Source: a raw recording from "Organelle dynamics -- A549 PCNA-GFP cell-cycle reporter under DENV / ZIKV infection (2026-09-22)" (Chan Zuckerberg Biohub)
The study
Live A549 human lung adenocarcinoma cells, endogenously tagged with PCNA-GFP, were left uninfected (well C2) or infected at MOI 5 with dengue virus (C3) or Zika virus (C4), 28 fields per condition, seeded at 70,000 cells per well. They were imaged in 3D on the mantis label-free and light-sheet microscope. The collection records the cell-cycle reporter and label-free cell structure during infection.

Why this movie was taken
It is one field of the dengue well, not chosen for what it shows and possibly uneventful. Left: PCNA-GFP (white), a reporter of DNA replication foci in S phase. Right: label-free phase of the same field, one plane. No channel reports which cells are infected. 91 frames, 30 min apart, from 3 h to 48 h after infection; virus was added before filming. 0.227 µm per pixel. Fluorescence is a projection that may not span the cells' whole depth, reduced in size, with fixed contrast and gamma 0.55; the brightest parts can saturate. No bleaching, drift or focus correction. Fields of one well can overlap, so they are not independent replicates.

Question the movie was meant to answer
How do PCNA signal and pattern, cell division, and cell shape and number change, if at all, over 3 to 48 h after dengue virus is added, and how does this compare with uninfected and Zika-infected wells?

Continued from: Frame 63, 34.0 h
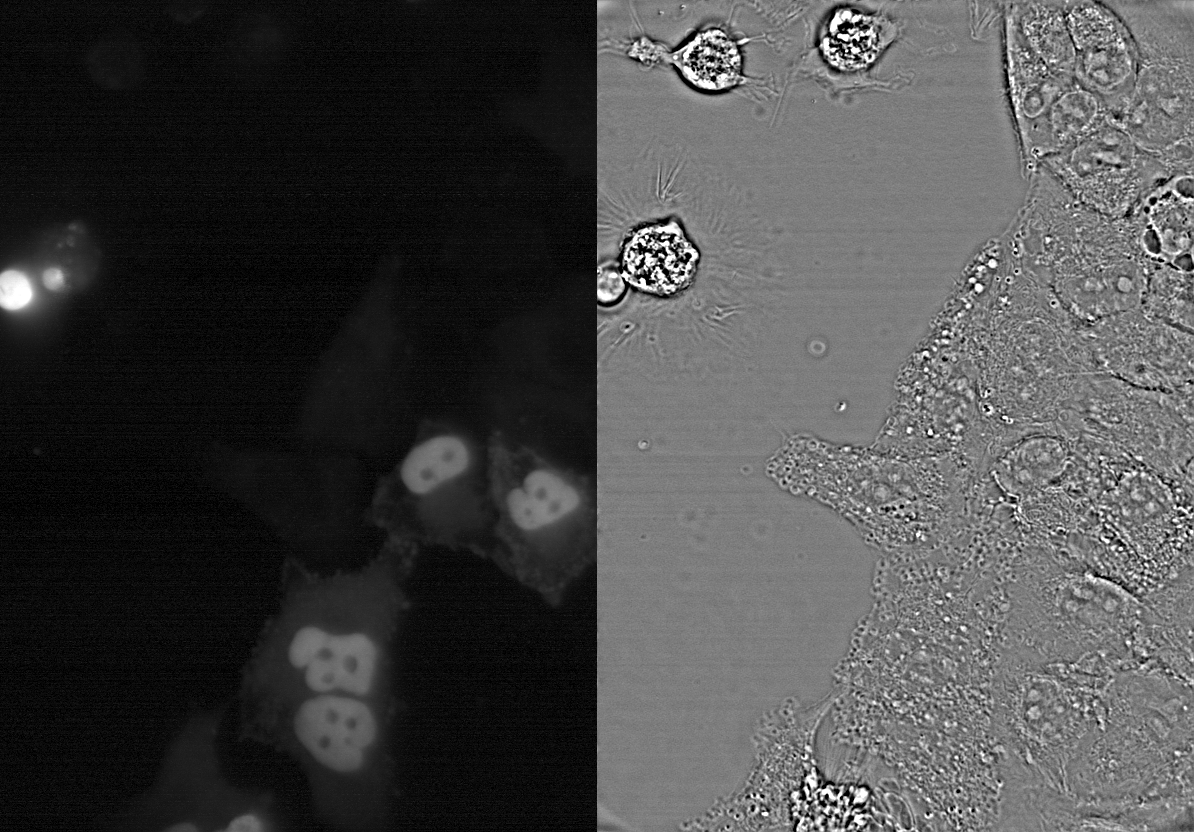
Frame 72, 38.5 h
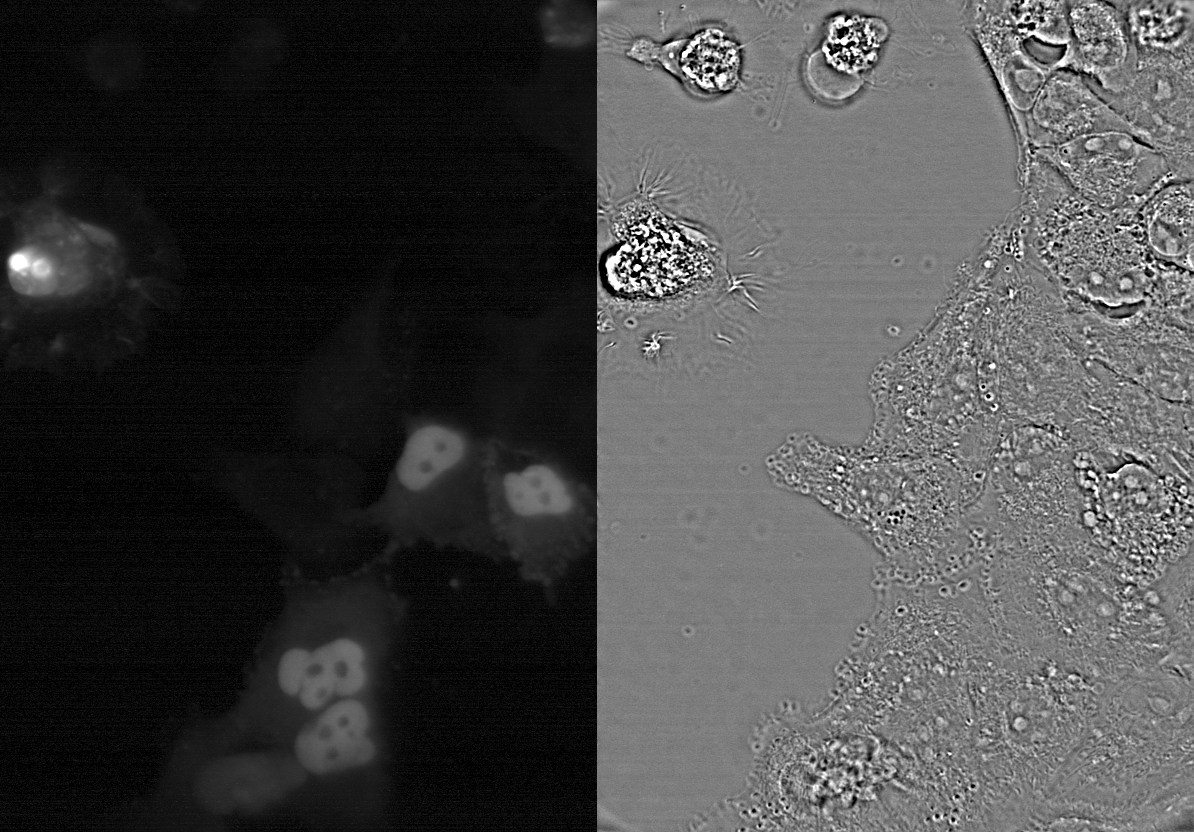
The S-phase cell that collapsed at the bottom of the sheet completes its death. Its condensed nucleus is still bright at 34.5 h; by 35 h PCNA has dropped sharply in brightness and fills a shrunken, lumpy body with no nucleolar gaps, as expected when a dying nucleus leaks its soluble proteins. The coarse granular mass stays compact and slides over flat cytoplasm that belongs to a neighbour, and it has not re-spread by 38.5 h.

In the isolated apoptotic cell, the bright PCNA body shrinks to small spots at 38 h, while diffuse signal fills the cell and reaches its thin adherent fringe by 38.5 h, so its nuclear remnants have probably ruptured. One detached dim cell grows a clear blister from 35 h, suggesting progression toward secondary necrosis.

Stress spreads among attached cells. The right-hand cell of the upper pair builds coarse vesicles around its nucleus, which shrinks by about a fifth between 34 and 36.5 h. Large clear vacuoles return in the upper group from about 35 h, granular masses gather there, one weakly fluorescent from 36 h, and another sheet cell fills with fine vesicles by 38.5 h. Dengue-remodelled ER or swollen endosomes could do this, but so could phototoxic stress. The four nuclei still lack foci 26.5 to 28 h after division, and the lower pair becomes more indented, consistent with prolonged G1 or cell-cycle exit.

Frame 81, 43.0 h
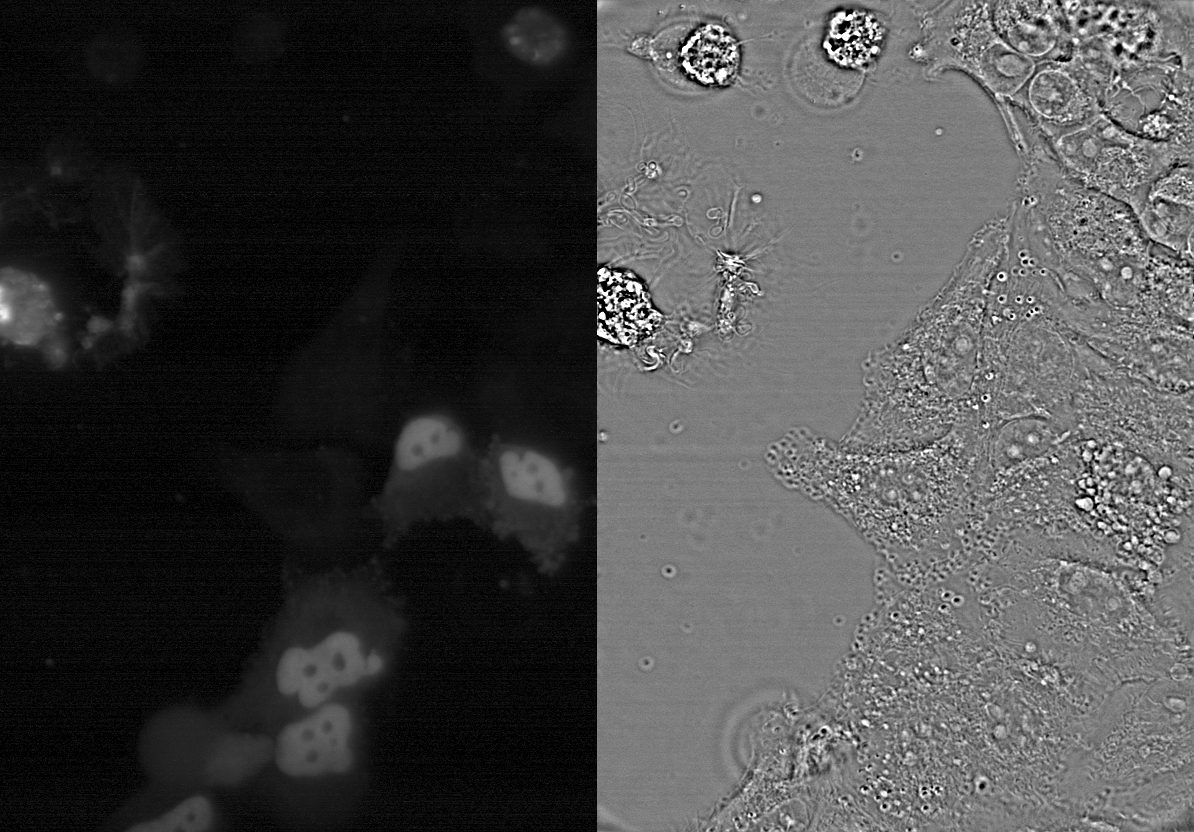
The dead cell at the bottom of the sheet now passes into secondary necrosis. It stays a dim, featureless body beside coarse granules, then between 42.5 and 43 h a smooth balloon swells from it, filled with faint, even PCNA. The plasma membrane has probably lifted off the cortex and taken in soluble protein as the body loses osmotic control. A brighter tagged nucleus with nucleolar gaps moves up into view beside it from 41.5 h, probably the living neighbour whose flat cytoplasm lay under the corpse.

The isolated apoptotic cell loses its grip: from 40 h its body pulls away, leaving PCNA-positive membrane remnants and retraction fibres. The body shifts partly out of view, taking its bright PCNA lumps with it, so their loss from the field is not evidence that they faded. Both detached dim cells now carry wide, low-contrast blisters, supporting secondary necrosis.

The vesiculated cell of the upper pair fills further with vesicles but keeps its nucleus. The four nuclei remain without foci 31 to 32.5 h after division, and one gains a small bud. Dengue, phototoxicity or general stress could explain this.

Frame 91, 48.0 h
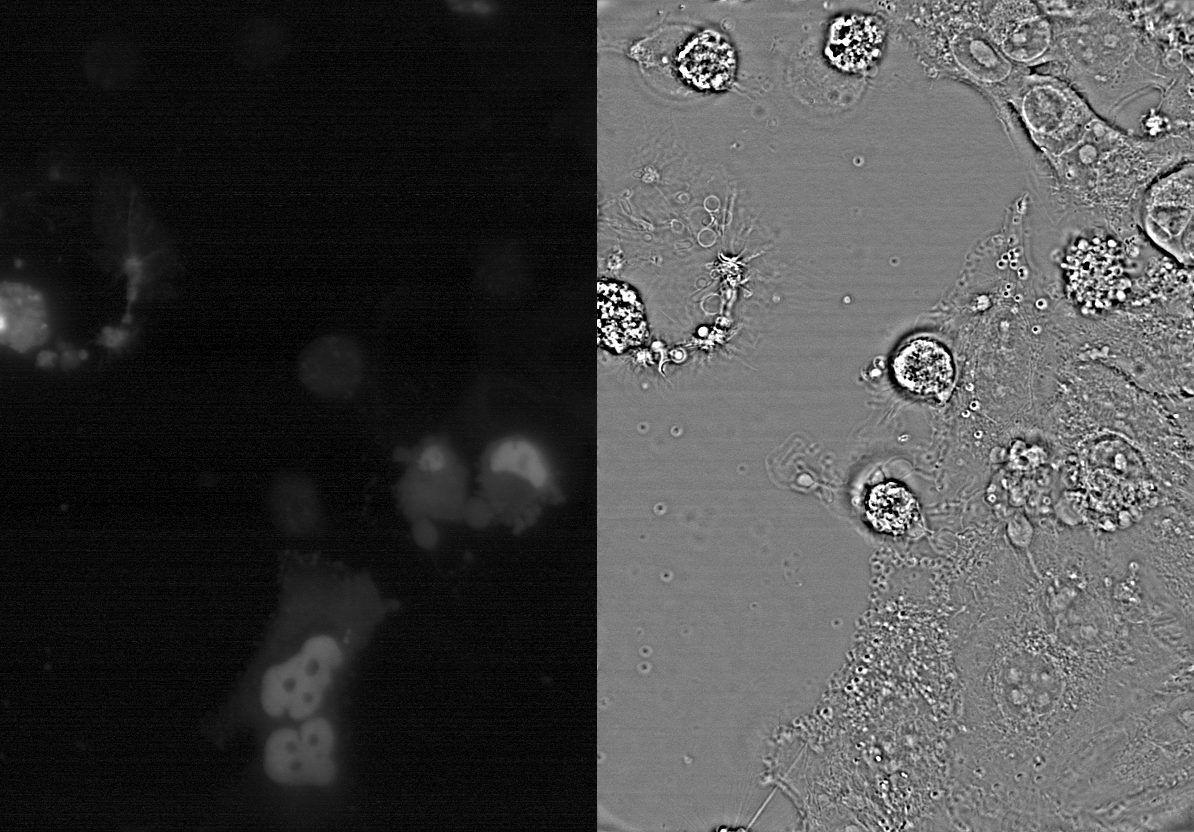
Death now spreads through the sheet, with four cells collapsing in about 4 h. The left cell of the upper tagged pair contracts by 44 h, its PCNA compacting into a bright, distorted nucleus. By 48 h it is blebbing, with only a small PCNA remnant amid diffuse signal, as expected in apoptosis when the nucleus condenses and later leaks. This cell had shown no replication foci since its birth, so it probably dies from G1 or quiescence. Two PCNA-dim margin cells shrink into granular masses at 44.5 and 46 h, then into balls that yield no daughters, so death fits better than mitosis. A further cell up the sheet becomes a granular ball by 47.5 h. The vesiculated cell rounds, its nucleus deformed into a cap, probably by vacuoles.

The ballooned corpse drifts at the margin from 43.5 h and is gone by 46 h together with its granular body, so it probably detached. The lower pair survives flat, without foci 36 h after division. The clustered timing fits dengue cytopathology in A549 cells, but from this field alone phototoxicity or deteriorating culture remains possible.

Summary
PCNA clamps DNA polymerases to replicating DNA, so it forms foci in S phase, is even in G1 and G2, and disperses through the cell when the nuclear envelope breaks down at mitosis. At 3 h three tagged sheet cells were in S phase. Their foci coarsened and disappeared (5.5 to 9 h), and after G2 phases of roughly 1 to 3 h all three divided between 8 and 12 h. Several PCNA-dim cells also divided, the last clearly at 29 h and probably one more by 30.5 h. Four followed daughters kept even PCNA, without evident S-phase entry; two were still like this 36 h after division. Of the nuclei at the bottom of the sheet, one showed foci for only about 3 h from 19 h, while another stayed in S phase from 22 h until its cell collapsed at 34 h.

The isolated cell was probably already in early S phase at 3 h and replicated until 18 to 18.5 h, stayed in apparent G2 for at least 6.5 h, then died at about 25.5 h without visible mitosis. Its nucleus fragmented and later leaked PCNA. Two PCNA-dim cells beyond the gap collapsed at 24.5 to 27.5 h. The S-phase cell that condensed at 34 h leaked its PCNA by 35 h, ballooned at 43 h and was gone by 46 h. Four more sheet cells collapsed from 44 h.

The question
This field answers it partly. Early replication and division proceeded without visible arrest (3 to 12.5 h; 3 and 8.5 h frames). From about 24.5 h cells died one after another, and no clear division was seen after about 30.5 h (31.5 and 48 h frames). Cell number probably rose early, then living cells were lost, but movement across the frame edge prevents a reliable count.

Comparison fields make the deaths the clearest difference. Three uninfected fields from the same experiment filled their gaps and stayed as near-continuous sheets with few dying cells at 48 h, and cells there went on dividing (at 38.5 h, for example). A second dengue field and one Zika field also collected many rounded, granular corpses, with dying cells already evident at 18 to 21 h. Because the uninfected cells were filmed with the same settings, light damage alone is an unlikely cause, although the dengue fields began sparser, only a few fields were compared, there is one well per condition, and no marker identifies infected cells. The long even-PCNA state is less telling: a pair of daughters in an uninfected field stayed even from 16.5 h to 47.5 h, and clear vacuoles also formed in uninfected cells. An uninfected cell that did cycle took about 7 h from division to its first foci, 13 h in S phase and 3 h in G2, so the isolated cell's S phase of about 15 h is only slightly long, whereas its G2 of at least 6.5 h is about twice as long. These are single cells, not averages.

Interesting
1. Tagged cells died from three different cycle states: the isolated cell after S phase, a bottom sheet cell while its PCNA was still in foci, and an upper-pair daughter that had shown no foci since birth. Death therefore does not seem tied to one phase, as might be expected if a cytoplasmic virus kills by stressing the cell as a whole. I am confident of the PCNA states, unsure of the cause. Test with dengue NS3 staining and a caspase reporter in many tracked cells.

2. The middle cell's daughters showed no S phase for 36 h and became lobed, almost touching nuclei, but uninfected daughters did both too. This may be ordinary quiescence: tagged-PCNA A549 cells can enter a prolonged, p21-dependent G0/G1-like state (PMC11876327). Cytokinesis may also have regressed, or sisters may overlap. Test with a CDK2 reporter, p21 staining and a membrane marker, with infected and uninfected cells side by side.

3. The curved nucleus held foci for only about 3 h, from 19 h, with no coarse late stage, against about 13 h in the uninfected cell. Replication may have been aborted, or PCNA may have gathered for DNA repair. Confidence is high for the brief foci, low for the reason; a pulse of EdU with a DNA-damage marker would decide.

